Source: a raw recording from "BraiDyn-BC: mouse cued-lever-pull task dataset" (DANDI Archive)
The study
25 mice were imaged over 15 sessions while learning to pull a lever with the right forelimb within 1 s of a tone for water, to relate cortex-wide activity to movement and learning. Rest and sensory stimulation were also recorded.

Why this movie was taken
One excerpt of many, not chosen for its content. Awake head-fixed male VG1-GC#78 (VGluT1-Cre::Ai162, 199 days), training day 3; 57 of 111 trials rewarded. Wide-field GCaMP6s in excitatory neurons through intact skull: population calcium, not single cells. Olfactory bulbs top, visual cortex bottom, left hemisphere left. Left panel: blue-excited fluorescence, fixed contrast. Right: blue minus violet dF/F (blood-flow correction; some vessel signal remains), brighter = more active, -6.7% to +32.6%, against each pixel's 25th percentile in the clip. 199 frames, 0-59.4 s, nine raw frames averaged per frame (about 0.3 s), so faster events blur. Scale not recorded. Tones with successful pulls: 3.9, 27.2, 37.0 s; water: 4.4, 27.8, 37.5 s. Many other pulls (e.g. 11.6-14.6, 18.0-20.2, 42.0-47.0 s) and licks occur. Load-sensor movement is highest at 44-48 s, also high at 18-20 and 38-40 s.

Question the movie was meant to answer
Does activity across dorsal cortex change around tones, pulls, licks, water and body movement, and if so where and when?

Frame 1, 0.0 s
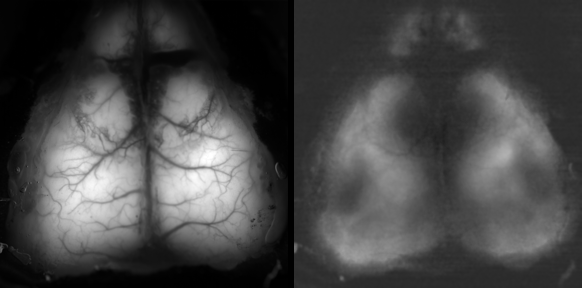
The mouse's dorsal cortex is being watched through intact skull, from the olfactory bulbs to visual cortex, with motor and somatosensory areas between. Excitatory neurons carry GCaMP6s, which brightens as spiking and synaptic input raise calcium, so each spot reports pooled cell bodies and neuropil, smoothed by the indicator's slow decay. The sagittal sinus and branching veins look dark because haemoglobin absorbs light. In other mouse studies, forelimb actions engage motor and somatosensory cortex, with a contribution from the opposite hemisphere (here the left), while licking recruits anterolateral motor cortex and body movement raises activity widely. The experiment asks which of these patterns accompany tone, pull, water and movement in an animal still early in training.

About 4 s before the first rewarded tone, the cortex is already unevenly active. Medial frontal cortex sits near its low reference level on both sides, whereas anterolateral frontal cortex, central parietal-somatosensory territory and the posterior visual margin are moderately raised. A lateral patch, perhaps whisker cortex, is quieter in each hemisphere. The pattern is largely bilateral, but the strongest focus lies in the right hemisphere, probably near limb somatosensory cortex. The bulbs show patchy elevation, possibly sniff-related. One frame cannot tell whether these signals are rising or decaying from earlier behaviour.

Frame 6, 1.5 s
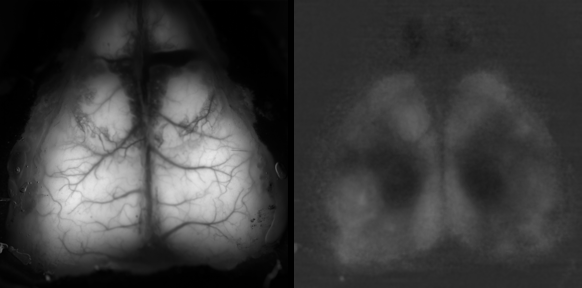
The cortex switches from one bilateral activity pattern to nearly its opposite, more than 2 s before the first rewarded tone. The limb-somatosensory and anterolateral frontal populations fade from about 0.6 to 1.2 s, so the raised activity noted at the start was mostly the tail of an earlier event, probably the lever pull logged as the clip opens, its decay stretched by GCaMP6s. Then, within about 0.3 s, excitatory neurons along the midline become active, from medial frontal cortex back to retrosplenial cortex, while central somatosensory-parietal cortex drops to or slightly below reference on both sides.

In resting rats, cingulate and retrosplenial populations cycle through recurring network states (PMC9931216), and callosal, thalamic and arousal inputs could impose something similar here. The rise is largest in retrosplenial cortex, about 8-9% on both sides, and smaller in the medial frontal foci, probably secondary motor cortex, where the left leads slightly. The formerly quiet left lateral patch brightens too, perhaps with whisking. The bulbs also fall. This could be spontaneous or self-initiated behaviour; residual blood-volume signal may deepen the troughs.

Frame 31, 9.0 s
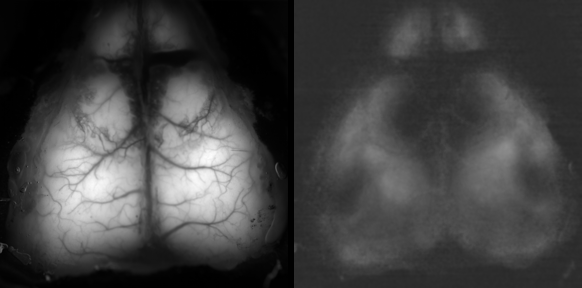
The cortex passes through a frontal-to-somatosensory sequence around the first rewarded trial, but part of it starts too early to be a response to the tone. By 2.4 s, medial frontal excitatory neurons, probably secondary motor cortex, are already near their peak on both sides. At tone onset they are only slightly stronger, joined by lateral somatosensory (probably whisker or orofacial) and posterior visual areas, while limb-parietal cortex stays low. This could be preparation, spontaneous movement or arousal.

By 5.4 s, after pull and water, frontal activity has collapsed and limb somatosensory cortex is active, with the olfactory bulbs. The right side is stronger, so this is not simply contralateral drive from the right forelimb; posture, the other limb or licking may contribute. Limb foci remain at 6.6 s while anterolateral strips, which had faded by the last lick contact near 5.7 s, brighten again. Nearly everything falls by 7.8 s, perhaps deepened by residual blood signal.

A new pull at 7.8-8.8 s, with licks at 8.1-8.4 s, is accompanied first by a brief retrosplenial rise and then, by 9.0 s, by the anterolateral, limb and bulb pattern. No tone or water comes with this pull, so the pattern is not specific to reward and probably reflects pulling, licking or their sensory feedback.

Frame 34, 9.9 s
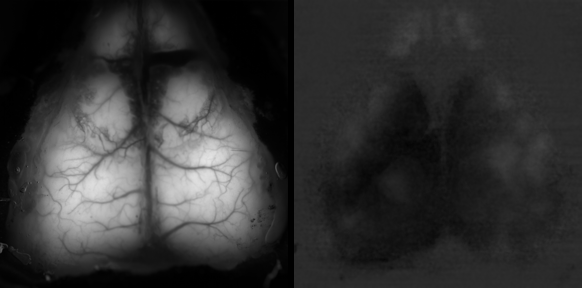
The cortex shuts down the anterolateral-limb pattern in under a second after the 7.8-8.8 s pull ends, falling into a widespread trough rather than switching at once to midline activity as it did near 1.5 s. Posterior and medial parietal populations fade first, by 9.3 s, while the right limb-somatosensory focus and anterolateral strips hold. By 9.6 s, activity has contracted to the weakening strips, the bulbs, a compact left focus, probably limb cortex, and a more lateral right one. The steepest fall comes by 9.9 s: most cortex lies below reference, more deeply on the left, the left focus survives only as a less-depressed patch, and weak activity lingers in right lateral somatosensory cortex and the bulbs.

Such a shared fall suggests that excitatory populations lose a common drive, perhaps thalamic, motor or arousal-related, once pulling and licking have stopped. It is quick for GCaMP6s decay alone, so residual blood absorption after the activity may deepen it. The trough precedes the 11.6 s pulls, but one instance cannot link it to preparation.

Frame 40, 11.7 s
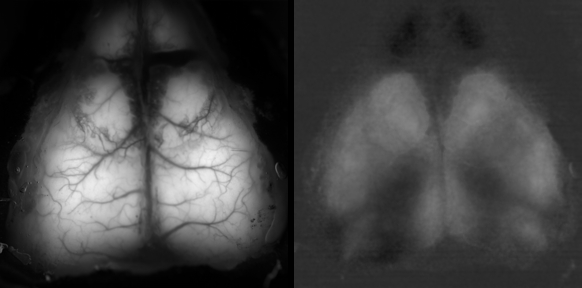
The cortex leaves its trough through a bilateral frontal-to-posterior recruitment that begins before the 11.6 s pulls, with no successful-trial tone nearby. The fall was not complete at 9.9 s: limb-parietal and posterior visual populations sink further, reaching their low near 10.5 s, just as medial frontal neurons, probably secondary motor cortex, begin to recover. Frontal activity builds slowly and lateral somatosensory (probably whisker or orofacial) cortex joins by 11.1 s. Both jump at 11.4 s, when retrosplenial cortex also rises. By 11.7 s the frontal foci have softened while retrosplenial and posterior visual areas strengthen; limb-parietal cortex, though recovering, remains lowest, and the bulbs stay below reference.

This resembles the pre-tone pattern, so it probably reflects self-initiated action, whisking or arousal rather than a tone response. The early ramp could be preparatory, but the 11.4 s jump may overlap the pull because of frame averaging. Near-symmetry argues against purely contralateral forelimb drive.

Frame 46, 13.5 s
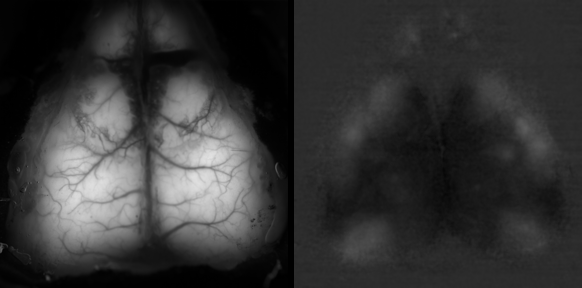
The cortex repeats the frontal-to-somatosensory sequence seen around the first rewarded trial, now as the mouse pulls and licks from 11.6 s without a successful-trial tone or water, so reward is not needed for it. At 12.0 s the limb-parietal trough fills while lateral somatosensory foci, probably orofacial or forelimb, sharpen. Medial frontal neurons, already halved by then, reach reference by 12.6 s as limb cortex climbs, strongest at 12.6-12.9 s and greater on the right; the bulbs rise too, possibly with sniffing. This order fits motor-related activity followed by touch and proprioceptive feedback, but the right bias again argues against drive from the right forelimb alone.

A second pulling bout starts at 13.0 s without licks. By 13.5 s limb, medial frontal and retrosplenial populations lie below reference although the lever is still being pulled, so limb activity does not simply track ongoing pulling. Anterolateral frontal strips and posterior visual patches, both weak at 13.2 s, hold or brighten bilaterally, so this trough is not a uniform shutdown. Lick contacts ended at 12.4 s, so other orofacial movement or arousal may sustain them; blood signal may deepen the centre.

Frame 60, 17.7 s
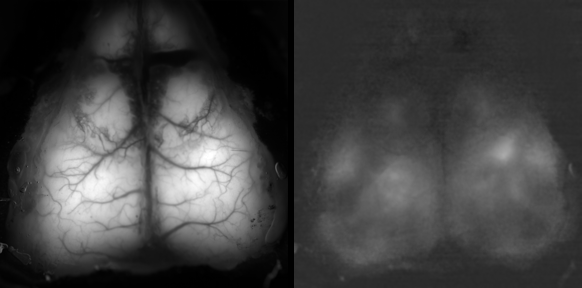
The cortex runs through another trough and frontal-to-somatosensory sequence, now around a short pull with licks, then raises limb cortex again without a clear frontal phase first. The trough still sparing anterolateral and visual patches at 13.5 s becomes nearly cortex-wide by 14.1 s, within the pulling bout, so pulling does not guarantee raised population activity. Medial frontal neurons recover first, from about 14.4 s, while limb-parietal and posterior visual areas stay low. Frontal and somatosensory cortex are both raised by 15.6 s, just after a pull begins at 15.1 s and licks at 15.3 s. By 16.2 s frontal activity has fallen, and limb and anterolateral populations peak with the bulbs.

The frontal recovery leads this pull by about half a second, so preparation remains possible; in other mice, motor and limb cortex change before self-initiated lever pulls (PMC9671502). A recurring arousal cycle that sets when the mouse acts is also plausible.

By 17.1 s most cortex fades, but a compact right site, probably forelimb somatosensory, persists. It intensifies by 17.7 s as left limb-parietal, lateral somatosensory and visual areas rise, with licks at 17.5-17.7 s and just before the 18.0 s pulls. Postural or left-limb input could sustain it.

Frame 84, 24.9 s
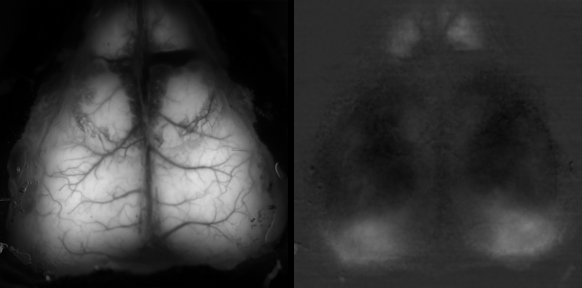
Limb-parietal cortex holds a strong bilateral activation during the 18.0-20.2 s pulls and vigorous body movement. The compact right forelimb site has spread across limb somatosensory and parietal cortex by 18.9 s, and the pattern persists at 20.1 s with visual cortex and the bulbs raised. The right bias has nearly gone, suggesting whole-body movement and proprioceptive feedback rather than right-forelimb drive alone. Paired lateral frontal foci meanwhile fall 2-4% below reference, though medial frontal cortex and the more lateral anterolateral strips do not. Inhibition or lost drive could explain this, but blood correction exaggerates it, since the uncorrected fluorescence falls by only about 1-2%.

After the pulls end, the limb pattern collapses by 21.3 s and the lateral frontal troughs deepen, leaving posterolateral activity, probably posterior whisker or lateral visual cortex. The familiar sequence then returns as a new pull and licks begin at 22.3-22.5 s, without a successful-trial tone: medial frontal and lateral somatosensory neurons at 22.5 s, then anterolateral, limb and bulb populations by 23.4-23.7 s. By 24.9 s frontal and limb cortex are in a trough, but visual patches and bulbs remain active, again not a uniform shutdown. The close timing favours pulling and licking, with their feedback, over a free-running cycle.

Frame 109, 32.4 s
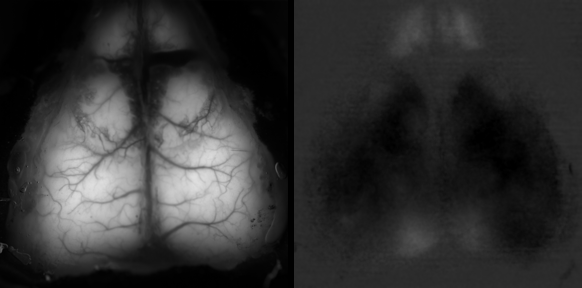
The cortex repeats its frontal-to-somatosensory sequence around the second rewarded trial, and the frontal phase again precedes the tone. By 26.1 s medial frontal and lateral somatosensory neurons are active while the left visual patch has collapsed. Near tone onset, retrosplenial cortex has joined along the midline and limb-parietal cortex forms paired, sharply bounded troughs. The tone may add to the retrosplenial rise, but a similar rise occurred near 11.4 s without a successful-trial tone.

By 28.8 s, after pull and water, limb and lateral somatosensory populations replace the frontal foci bilaterally, fitting movement and sensory feedback. Anterolateral strips, probably orofacial cortex, fade to about 1% late in the 27.9-29.4 s licking and rise to about 8% by 30.0 s, after the last contact, so they do not simply follow tongue contact; swallowing, chewing or other face movement is a guess. Medial frontal cortex rejoins the still-active strips by 31.2 s, as another pull (30.9 s) and licks (31.1 s) begin; the two were also active together near 11.7 and 23.4 s, so these populations are not always opposed. By 32.4 s most cortex is in a trough, sparing the bulbs and medial posterior, probably medial visual or retrosplenial, patches.

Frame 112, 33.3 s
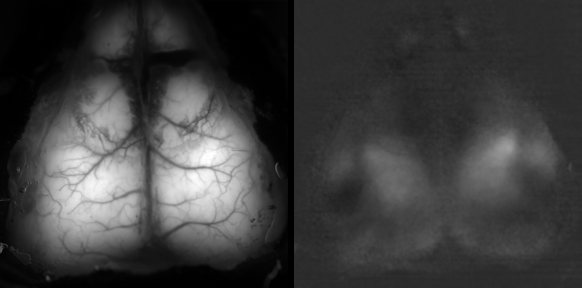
The cortex climbs out of its trough directly into limb-parietal activity as a short pull (32.6-33.1 s) and licks (from 32.8 s) begin, without the medial frontal phase that led most earlier cycles. At 32.7 s frontal and lateral populations are still depressed and the medial posterior patches and bulbs are fading. By 33.0 s the whole cortex has lifted, but frontal cortex only recovers to near reference, whereas limb-parietal and lateral somatosensory neurons rise above it on both sides. By 33.3 s they have strengthened, most sharply at a compact right site, probably forelimb somatosensory cortex, like the one seen before the 18.0 s pulls.

So the frontal phase is not required for limb activation or for a pull. The speed and symmetry suggest sensory feedback or a shared drive, such as thalamic input during pulling and postural adjustment, with left-limb input perhaps adding the right bias. A lateral patch, probably whisker cortex, stays low, most clearly on the left, so recruitment is selective. The bulbs fall as limb cortex rises, so their earlier pairing is not fixed; sniffing may vary separately. No successful-trial tone is near.

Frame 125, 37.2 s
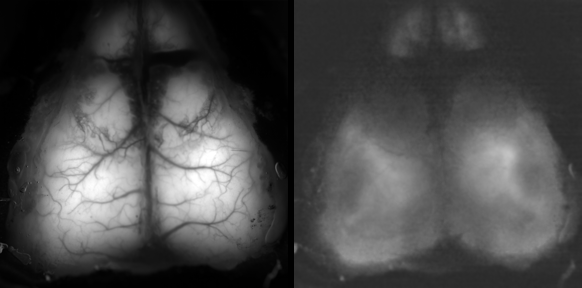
The cortex completes its frontal-to-somatosensory switch before the third successful-trial tone, so the tone cannot have started it. The limb pattern holds through 33.9 s while medial frontal neurons dip, then collapses by 34.5 s. After a brief false start near 34.8 s, medial frontal cortex, probably secondary motor, begins recovering at 35.4 s as limb-parietal populations form paired, compact troughs and anterolateral strips fall. Frontal foci peak at 36.0 s, joined by lateral somatosensory cortex, mostly on the right, as the mouse licks at 36.1-36.5 s.

By 36.6 s activity is widespread, sharpest at the right, probably forelimb somatosensory, site. No pull is logged until 37.4 s, so the limb phase can follow licking without a pull, though other movement may accompany it. Around the first two rewarded tones the cortex was still in its frontal phase; here the tone arrives later, supporting a sequence set by the animal's own actions or arousal.

At 37.2 s, before water, frontal activity has partly faded while limb, left anterolateral and visual populations strengthen and the bulbs rise from near reference. Reward cannot explain this; the tone, preparation or onset of the pull, sniffing or the onset of body movement could contribute.

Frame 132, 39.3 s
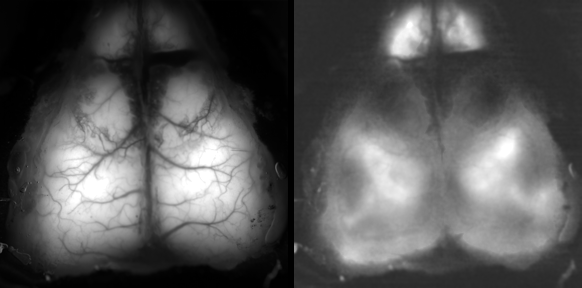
The limb somatosensory and parietal populations move into another strong, sustained activation as the mouse holds a long pull from 37.4 s through the third water drop and the 38-40 s body movement. The right site, probably forelimb somatosensory cortex, strengthens first, just after water. The left limb-parietal population catches up by 38.4 s, and both hold through 39.3 s while lateral whisker patches stay lower. This repeats the 18-20 s pattern, so pulling and movement with touch and proprioceptive feedback explain it better than reward. No lick contacts are logged in this interval, so licking is an unlikely cause.

Paired lateral frontal foci sink slightly below reference from about 38.1 s, deepest on the right, and partly recover by 39.3 s. Medial frontal tissue beside them does not share the dip and rises, so this is a local loss of drive or inhibition, possibly exaggerated by residual blood signal, rather than shutdown of all frontal cortex. The bulbs climb steadily while the limb plateau levels off and without licks, so sniffing or arousal may drive them separately; posterior visual cortex also strengthens late.

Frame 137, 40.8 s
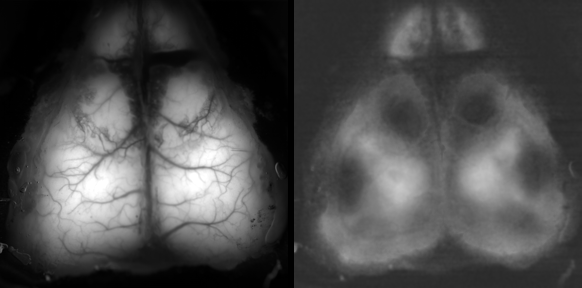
The limb somatosensory network winds down as the 38-40 s movement and the long pull (to 40.5 s) end, but unevenly. The right site, probably forelimb somatosensory cortex, stays strong through 39.6 s and then fades, along with its left counterpart, while more medial and posterior populations, probably hindlimb or trunk cortex, persist as paired rounded foci at 40.8 s. Forelimb input may stop first while posture or hindlimb activity continues. The decline is gradual, unlike the abrupt collapse near 9.9 s, so slow GCaMP6s decay could account for part of it.

The bulbs lose much of their signal from 39.9 s and visual cortex dims, fitting waning arousal or sniffing. The lateral frontal foci that dipped near 39 s go on recovering, to about 5% above reference, as the anterior frontal rim brightens. A different, more medial and posterior frontal pair now fades into sharply bounded troughs, still slightly above reference, and the lateral whisker patches weaken. This suggests that drive moves between neighbouring frontal populations, though faint bright vessels nearby show that residual blood signal may exaggerate the troughs.

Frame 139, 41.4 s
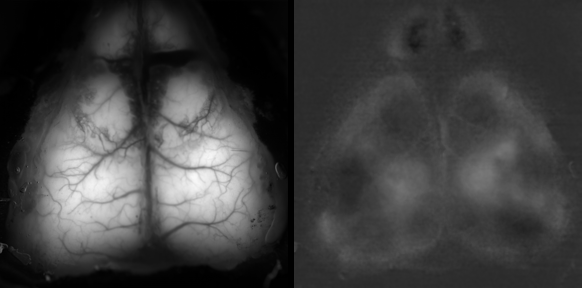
The limb network's slow wind-down becomes a rapid loss of activity across both hemispheres, now that the long pull has ended, while the most depressed areas begin to recover. From 40.8 to 41.4 s the paired limb-parietal foci lose much of their signal, the left faster. On the right, the compact, probably forelimb, site outlasts its left counterpart and is now about as active as the neighbouring medial focus, so an earlier stop of forelimb input shows most clearly in the left hemisphere. GCaMP6s decay after input ends could account for much of this fading.

Medial frontal cortex and the left whisker patch deepen until 41.1 s, then refill by only 1-2% at 41.4 s as the active areas keep falling. Fading fluorescence alone cannot explain that opposite change; released inhibition, returning drive or clearing blood signal could. The blood explanation is serious, because the uncorrected frontal fluorescence is still above its own reference at 41.1 s. The frontal rise precedes the 42.0 s pulls, but is too small to call preparatory.

The bulbs drop below reference centrally, and right visual cortex forms a new trough while a left posterolateral focus remains. Waning sniffing or arousal could contribute.

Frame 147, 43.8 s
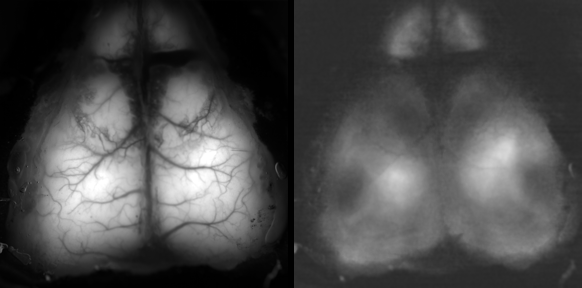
The cortex re-enters limb-parietal activation as a new pull (42.0-43.1 s) and licks (42.1-43.4 s) begin, without a tone from a successful trial. The slight recovery at 41.4 s does not last: by 41.7 s frontal and lateral populations sink to or just below reference, leaving weak limb foci and the compact right, probably forelimb, site.

By 42.3 s, just after the pull starts, excitatory neurons rise broadly, including frontal and retrosplenial cortex, so movement-related or arousal drive shared through the thalamus is likely. Activity then becomes selective: lateral somatosensory bands strengthen by 42.6 s, and limb populations climb steadily to 43.8 s as the bands and frontal cortex weaken. The left focus is compact and medial, perhaps hindlimb or trunk cortex, while the right extends into the forelimb site. Whisker patches stay lower.

Limb activity keeps climbing after the pull ends at 43.1 s, ahead of the strongest recorded movement at 44-48 s, so postural preparation, early movement or lingering feedback could contribute. The bulbs recover later than cortex, mostly after 42.6 s, possibly with sniffing.

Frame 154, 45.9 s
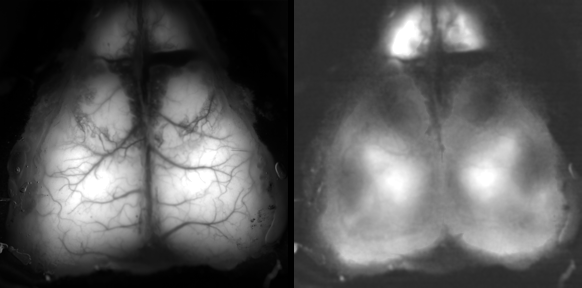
The limb somatosensory and parietal network enters its third strong bilateral activation, during the clip's most vigorous body movement, with pulling under way and no successful-trial tone or water nearby. The build-up does not run straight on: limb activity levels off on both sides at 43.8-44.4 s, around a pause in pulling, then surges by 45.0 s after pulls resume at 44.1 s, the left medial focus slightly ahead. By 45.9 s the strongest foci are medial, perhaps hindlimb or trunk cortex, with forelimb extensions on both sides. The near-symmetry fits whole-body movement and proprioceptive feedback better than right-forelimb drive alone.

Paired lateral frontal populations sink to about reference as the limb network climbs, are lowest near 45.3 s, then partly refill while limb activity stays high, so their loss does not simply mirror limb activation. Midline tissue rises instead. Local inhibition or lost drive could explain why they lag their neighbours, but the uncorrected fluorescence there stays 1-3% above its reference, so blood correction creates much of the apparent dip.

The bulbs start rising before the limb surge and become intensely active, especially the left, possibly with sniffing or arousal.

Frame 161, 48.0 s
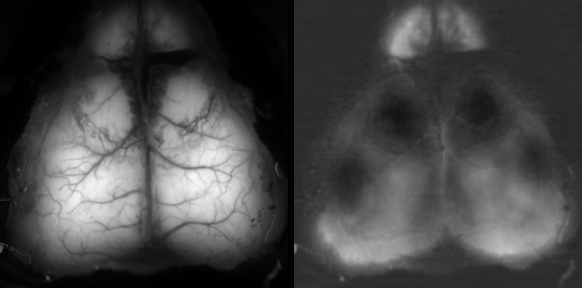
The limb somatosensory network peaks and then loses its drive around the end of the pulling bout. The left medial focus and its probable forelimb extension outgrow the right by 46.2 s, as the last pull starts, and stay strong through 46.8 s. Unlike the earlier right-biased activations, this lead fits added contralateral input from the right forelimb on top of a bilateral body-movement signal, though one instance is weak evidence.

Between 46.8 and 47.4 s, bracketing the end of that pull at 47.0 s, both sides fall sharply, the forelimb extensions more completely than the medial, perhaps hindlimb or trunk, foci. By 48.0 s only weak limb activity remains. Movement averages high over 46-48 s, but the record does not show when within those 2 s it stopped, so limb activity may simply have followed it; GCaMP6s decay probably smooths the fall.

Frontal populations refill only partly at 46.2 s, then sink with the whisker patches into paired troughs. These dip to or below reference only after blood correction: the uncorrected fluorescence is still 2-5% above its own reference, so they cannot be read as silenced cortex. Posterior visual cortex and the dimming bulbs outlast the limb network, perhaps through lingering arousal or sniffing.

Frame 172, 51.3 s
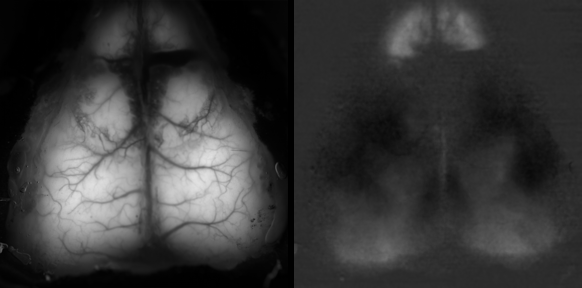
After the strongest movement, the cortex falls into a trough, rebounds with a new pull and falls again in about 3 s, without a successful-trial tone or water nearby. By 48.6 s the separate frontal and whisker troughs have merged into deep bilateral bands, as limb-parietal and visual activity fades. The bands' depth is largely a product of blood correction, because the uncorrected fluorescence there is at or above reference. Medial frontal cortex starts to refill by 48.9 s, and by 49.2 s paired lateral foci appear at or just behind the whisker patches, perhaps with whisking.

By 49.8 s, as the mouse pulls and licks from 49.5 s, excitatory neurons across almost the whole dorsal cortex have risen above reference, as at the 42.0 s pull. Activity then narrows to limb cortex, peaking near 50.1-50.4 s at the right, probably forelimb, site, while frontal and whisker populations sink by 50.7 s. The frontal refill leads the pull by about half a second, so preparation or rising arousal may start the sequence before movement feedback takes over.

By 51.3 s retrosplenial cortex has joined the trough and limb cortex is back near reference. Visual cortex stays weakly active, and the bulbs, which dipped centrally at 49.2 s, have recovered and outlast the limb burst, perhaps with sniffing.

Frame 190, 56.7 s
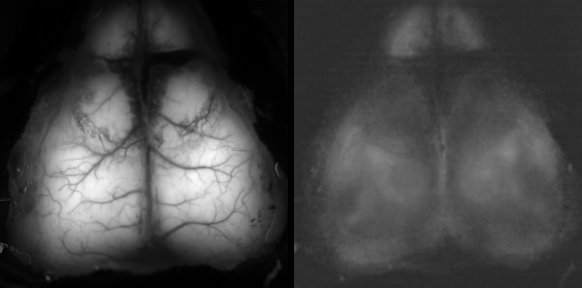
The cortex runs its frontal-to-somatosensory sequence twice in about 5 s, each time around a short pull with licks (pulls at 53.2 and 55.9 s), with no successful-trial tone or water and after the strongest movement has passed. Medial frontal excitatory neurons recover first at 52.2 s. By 53.1 s they are joined by lateral somatosensory cortex, while limb-parietal populations form paired troughs. By 54.0 s, after the pull, limb cortex, anterolateral strips and bulbs are active as frontal activity fades. A cortex-wide trough follows at 54.9 s, then frontal foci return at 55.8 s and broad limb-anterolateral activity at 56.7 s.

This near-symmetric repetition ties the sequence to pulling and licking rather than to reward. The early frontal rises, up to about 1 s before each pull, could be preparation or a recurring arousal drive that makes pulling more likely. The cycles are not identical: right posterior visual cortex stays active during the first frontal phase but both visual areas are deeply depressed in the second, so vision follows partly separate inputs. Frontal cortex also stays moderately active at 56.7 s. The bulbs rise with limb cortex both times and outlast it in the first, lingering at 54.9 s, perhaps through sniffing; residual blood signal may deepen the trough.

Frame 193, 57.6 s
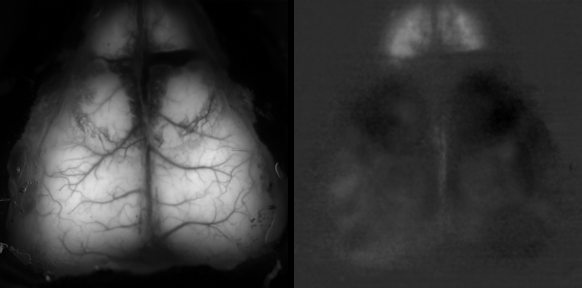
The cortex ends the second cycle with another withdrawal of activity after the pull stops at 56.5 s, and it spreads broadly from front to back. Lateral frontal populations drop by 57.0 s, the right first, while limb-parietal cortex is still active. By 57.3 s both frontal troughs have formed, the right anterolateral strip has faded and right visual cortex is dimming. The limb foci decline more gradually and are close to reference by 57.6 s. Frontal neurons probably lose drive or are inhibited before limb input stops, after which GCaMP6s decay smooths the limb fade.

The fall is uneven: a left posterolateral focus, perhaps whisker cortex, outlasts the limb network, as near 41.4 s. The persistent bright midline strip follows the sinus, so it is probably residual vessel signal.

The bulbs brighten further as cortex falls, reaching about 11-12% when most cortex is at or below reference, as they also outlasted limb cortex in the previous cycle. They may follow sniffing or olfactory input rather than the drive shared across cortex.

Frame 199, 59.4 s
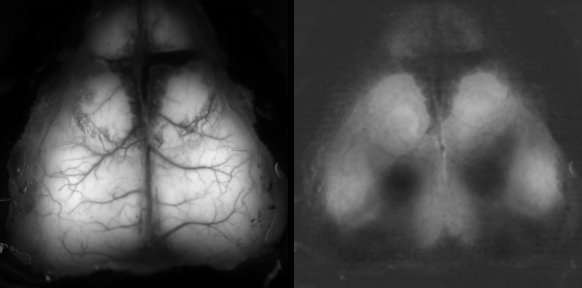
The cortex finishes the clip by starting another frontal-led cycle as a lever pull begins at 59.2 s, with no successful-trial tone, water or lick contacts nearby. The withdrawal first becomes cortex-wide by 58.2 s. Medial frontal excitatory neurons, probably secondary motor cortex, lift slightly above reference at 58.5 s with a faint right lateral focus, but this start stalls at 58.8 s while limb-parietal and visual populations stay at their lowest. Frontal and lateral somatosensory, probably whisker or orofacial, cortex then jumps on both sides by 59.1 s, a frame that already includes the pull, and retrosplenial cortex follows by 59.4 s, when medial frontal activity, about 18%, is the strongest of the clip.

This weak start, sudden jump and retrosplenial recruitment resemble the sequence at the 11.6 s pull. The small lift, up to about 0.7 s before the pull, could be preparation or arousal; the jump may equally be motor command, whisking or feedback, which 0.3 s frames cannot separate. Limb cortex stays in paired troughs as visual cortex recovers towards reference, suggesting selective inhibition or missing input. The bulbs stay low as frontal cortex rises, again following separate inputs. The frontal phase therefore does not need a rewarded tone or licking, but it cannot be separated here from the pull itself.

